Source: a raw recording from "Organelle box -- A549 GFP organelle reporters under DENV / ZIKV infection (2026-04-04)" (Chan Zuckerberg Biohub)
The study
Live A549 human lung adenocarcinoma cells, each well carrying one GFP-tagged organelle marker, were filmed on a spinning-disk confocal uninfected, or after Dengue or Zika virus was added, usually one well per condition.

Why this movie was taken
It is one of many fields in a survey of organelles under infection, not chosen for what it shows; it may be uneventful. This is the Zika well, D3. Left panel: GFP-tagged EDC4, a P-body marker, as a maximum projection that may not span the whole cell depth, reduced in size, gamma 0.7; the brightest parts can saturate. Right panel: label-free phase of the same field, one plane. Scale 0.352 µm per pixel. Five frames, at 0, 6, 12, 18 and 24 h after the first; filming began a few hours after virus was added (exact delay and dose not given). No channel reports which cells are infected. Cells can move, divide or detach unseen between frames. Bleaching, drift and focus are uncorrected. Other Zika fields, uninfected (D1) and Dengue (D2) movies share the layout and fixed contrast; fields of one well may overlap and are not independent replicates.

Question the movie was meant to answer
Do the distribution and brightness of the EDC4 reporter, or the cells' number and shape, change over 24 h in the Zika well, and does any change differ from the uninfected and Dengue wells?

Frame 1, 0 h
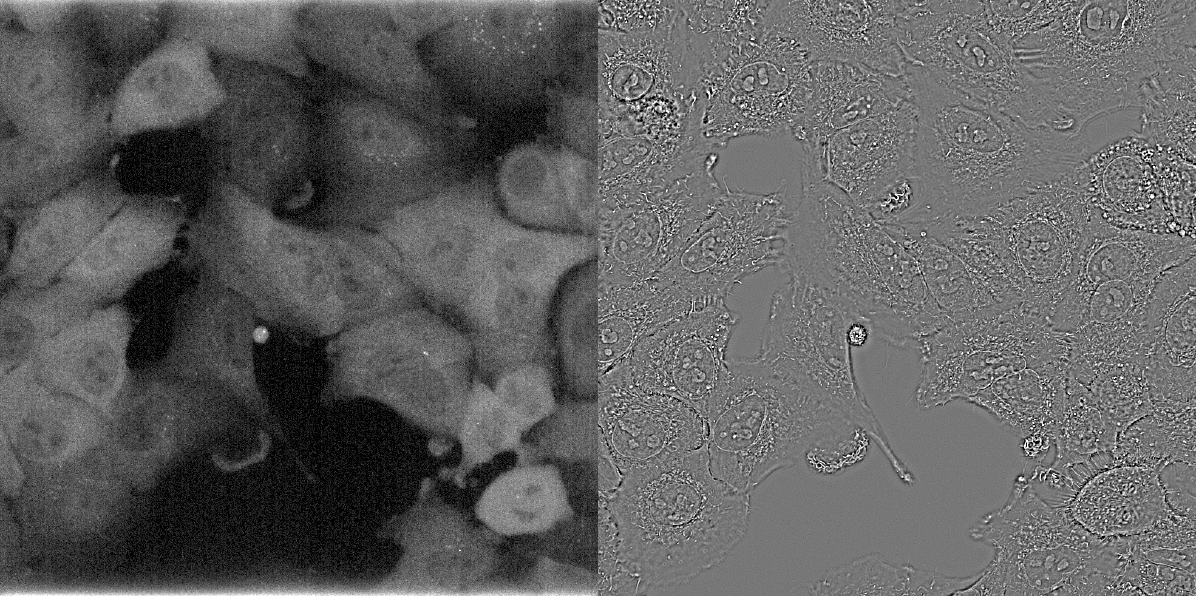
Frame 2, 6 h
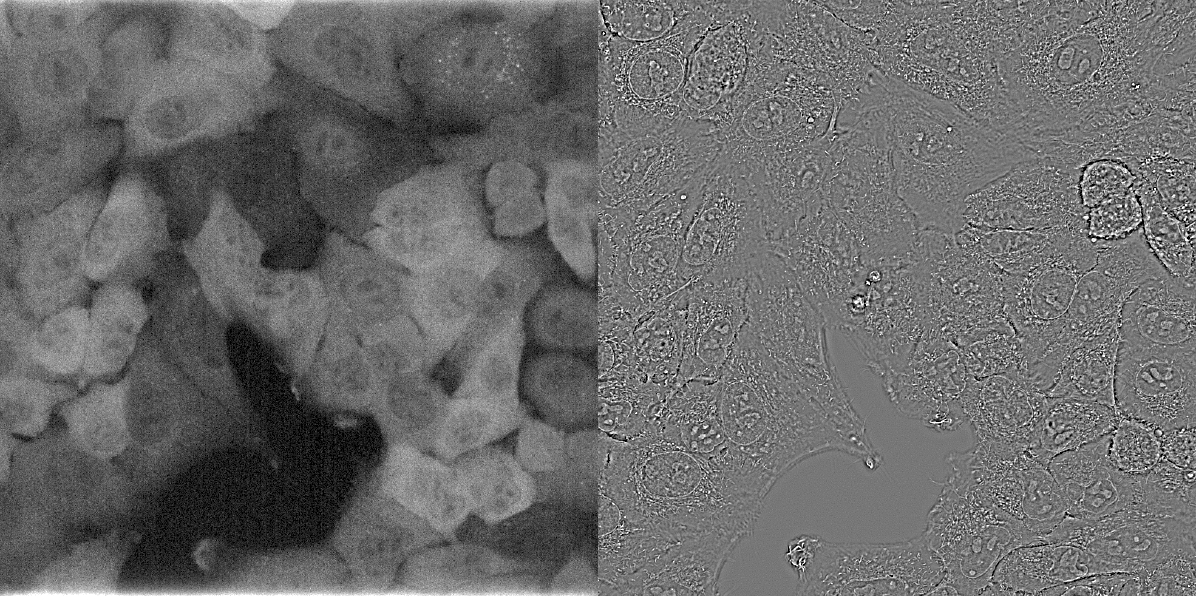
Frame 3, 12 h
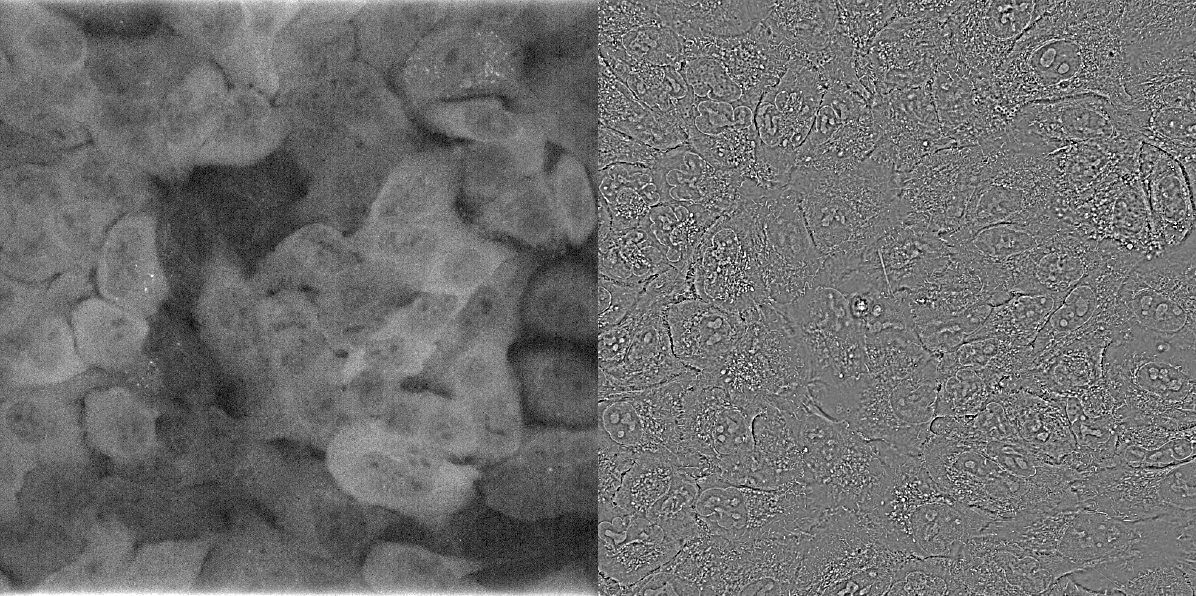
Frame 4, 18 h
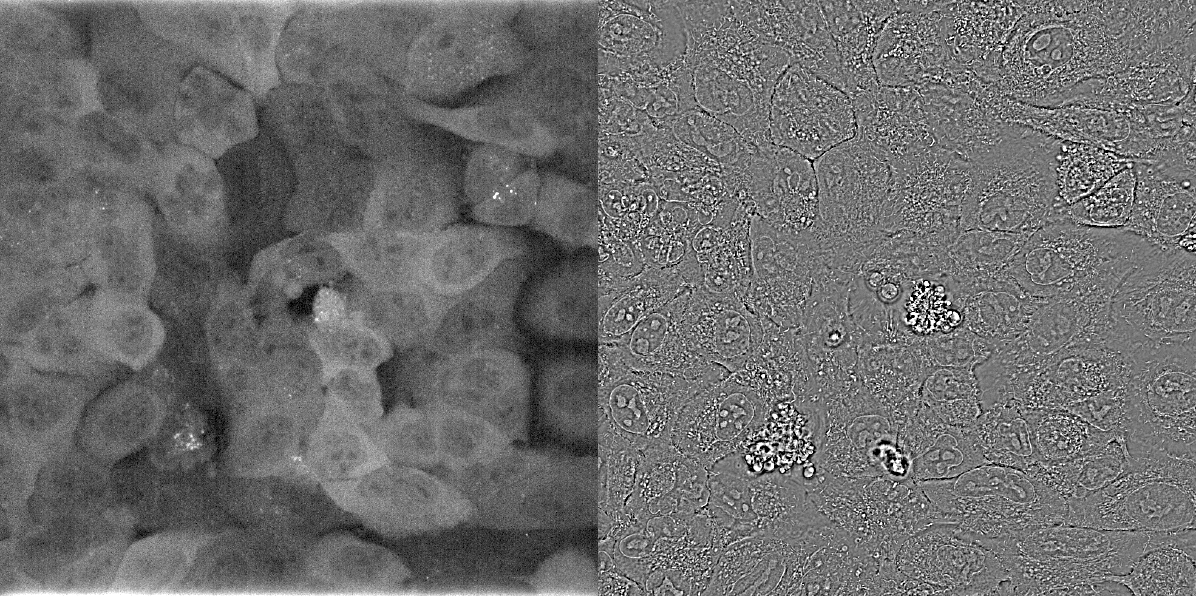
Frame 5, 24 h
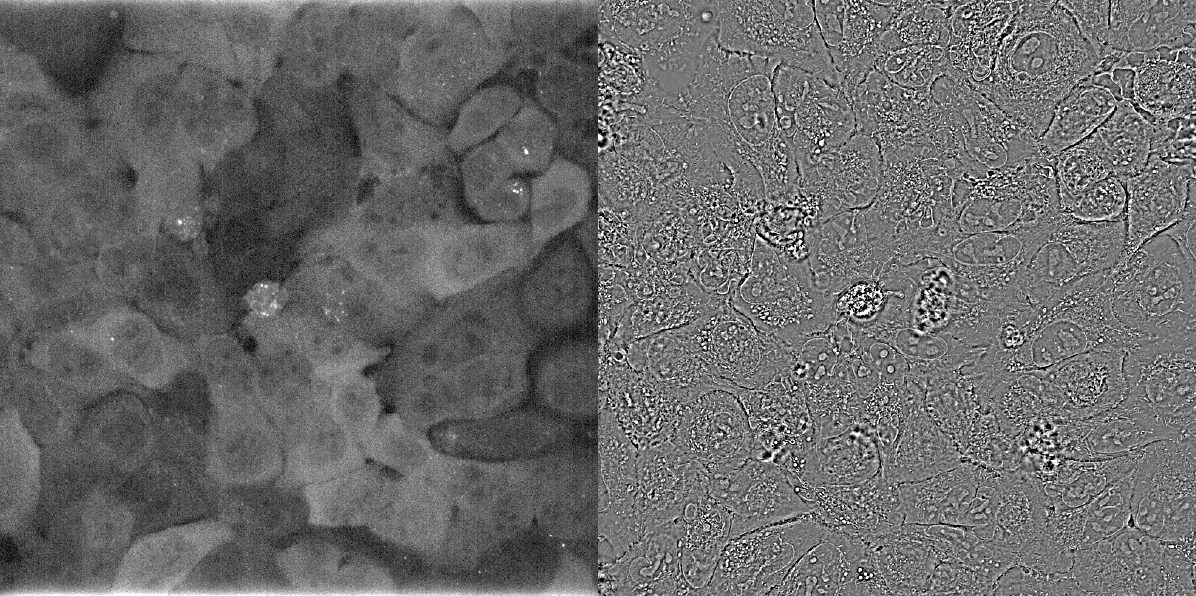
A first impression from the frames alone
Nuclei become lobed or notched before most deaths, and some look flower-like rather than simply dented. Lobed nuclei first become common at 12 h. At 18 h two upper-left cells show several dark rounded lobes against brighter cytoplasm, and a similar outline is seen nearby at 24 h. A single perinuclear mass explains one dent well but several lobes less well. Inference: options are viral replication material or ER wrapping the nucleus, cytoskeletal collapse around it, or multilobed or multinucleate cells after failed division. Known from other work: Zika reorganises perinuclear ER and cytoskeleton. Prior comparison found such nuclei rarer in uninfected fields, but no marker shows infection.

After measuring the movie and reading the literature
Many-lobed nuclei are commoner in one Zika well
In one well of lung cancer cells given Zika virus, 33 of 231 nuclei scored between 12 and 24 h had several lobes, against 5 of 161 in one uninfected well, but it is untested whether the lobed cells were infected.

Two parts of the finding remain untested: whether the lobed cells were infected, and whether lobing comes before death. No marker reports virus. A dead mass at 24 h lies near, but not at, one lobed cell's earlier place.

A549 nuclei are normally oval, some with one dent where organelles gather. The first reader saw notched and flower-like nuclei from 12 h. The phase panel can check this, since it shows nuclear outlines. At 0 and 6 h the main movie's nuclei look nearly all smooth; at 12 h a patch of neighbours is deeply lobed, 6 of 10 in one tile. The two 18 h cells singled out are poorer examples: one lacks a clear phase outline, and in the other several dark GFP spots coincide with nucleolus-like bodies, which a projection can make look like petals.

I scored shuffled phase tiles blind to condition. Pooled over 12-24 h, nuclei with two or more notches were 33/231 in Zika, 5/161 uninfected and 8/82 Dengue. The difference holds without the 12 h patch (27/221), by tile (22/30 against 4/20) and in tiles matched for crowding (21/151 against 5/132). Single dents did not differ (22/231 against 20/161).

Several results cut the other way. Round 2 alone was not significant (11/93 against 4/75), nor was 24 h alone (11/89 against 3/68). ZIKV_5 alone was not different from control (6/79). Zika did not differ from Dengue, and the blind 0 h sample (0/15) is too small to establish a rise with time. The same cells recur across frames, scoring was by eye, debris partly unmasks Zika tiles, and one well per condition means wells, not viruses, are compared.

The likeliest cause, by inference, is infected-cell remodelling. The nearest paper opened reports Zika's ER compartment bending the nucleus into a bean shape, Dengue likewise; several replication clusters converging on the nucleus or cytoskeletal rearrangement could give several indentations. Yet the known single concavity is what was not enriched. A local clone or well effect, and faulty division, remain open; six-hour gaps hide divisions.

The record has no paper and no nuclear shape result. Nuclear distortion by Zika is known; a count of multilobed nuclei was not found in the passages read. This is a new case of a known kind. The deciding test is DNA, lamin and double-stranded RNA labels in replicate wells, comparing virus-positive and virus-negative neighbours with division history.

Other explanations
1. Well difference, local clone or neighbourhood, not virus: about 30%. For: one well per condition; the strongest patch is neighbouring cells; ZIKV_5 is near control; lobes occur uninfected. Against: still present without that patch (27/221 v 5/161) and in density-matched tiles, so crowding alone is unlikely.
2. Faulty division giving multilobed, multinucleate or micronucleated cells: about 15%. For: some petals look like closed separate circles; Zika mitotic and centrosome defects are reported (abstracts only). Against: one opened study saw normal spindles in its few mitotic cells. Not testable at 6 h steps.
3. Imaging or scoring artefact: about 5% for the whole difference, but real for some 18 h GFP petals, where nucleoli and maximum projection can mimic lobes. Phase is one plane, so overlapping or tilted nuclei can look lobed or smooth; focus was not matched between wells. Scoring was by eye.
4. Early apoptosis: low; scored cells were flat and attached, but fate was not tracked.

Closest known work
Nearest: PMC8699624 (opened at matched passages): mature Zika viroplasm in 79% of infected cells at 24 h and 23% at 12 h; nucleus typically a concave 'bean-like' shape beside it; Dengue similar, apparently slower. Same: viruses, time window, nuclear distortion. Differs: one concavity, infection stained. Left as possibly new: several lobes per nucleus, in living A549 cells, without more single dents.
PMC10766649 (opened at passages): actin, microtubules and intermediate filaments rearrange around the nucleus, SUN2 needed; no lobing in passages read.
PMC10754076 (opened at passages): several ER replication clusters converge beside the nucleus; no nuclear shape result seen.
PMC13288479 (opened, search terms for nuclear shape gave no match): by abstract, Zika vesicles cluster on one side of A549 nuclei with aggresomes.
PMC12968617 (opened, no nuclear-shape passage): by abstract, vimentin cage in Zika and Dengue.
PMC13517270 (opened at passages): NS3 builds a replication-compartment-like structure; no lobing seen.
PMC13325906 (not opened, abstract): heat stress gives kidney-shaped nuclear invaginations with intermediate filament collapse; other trigger.
PMC5180086 and PMC5303270 (not opened): Zika mitotic and centrosome defects.

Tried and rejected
18 h GFP petals as main evidence: partly rejected. Single dents as the Zika sign: not enriched, 22/231 v 20/161. Crowding as the whole cause: unlikely after density matching. Zika-specific over Dengue: not supported, p = 0.35. Round 1 odds ratio of 16 fell to 2.4 in round 2; the pooled value is reported. Intensity readings at wrong zoom scale replaced by a check. Larger fate views and outline tracing failed at the picture limit, so no objective shape index exists.

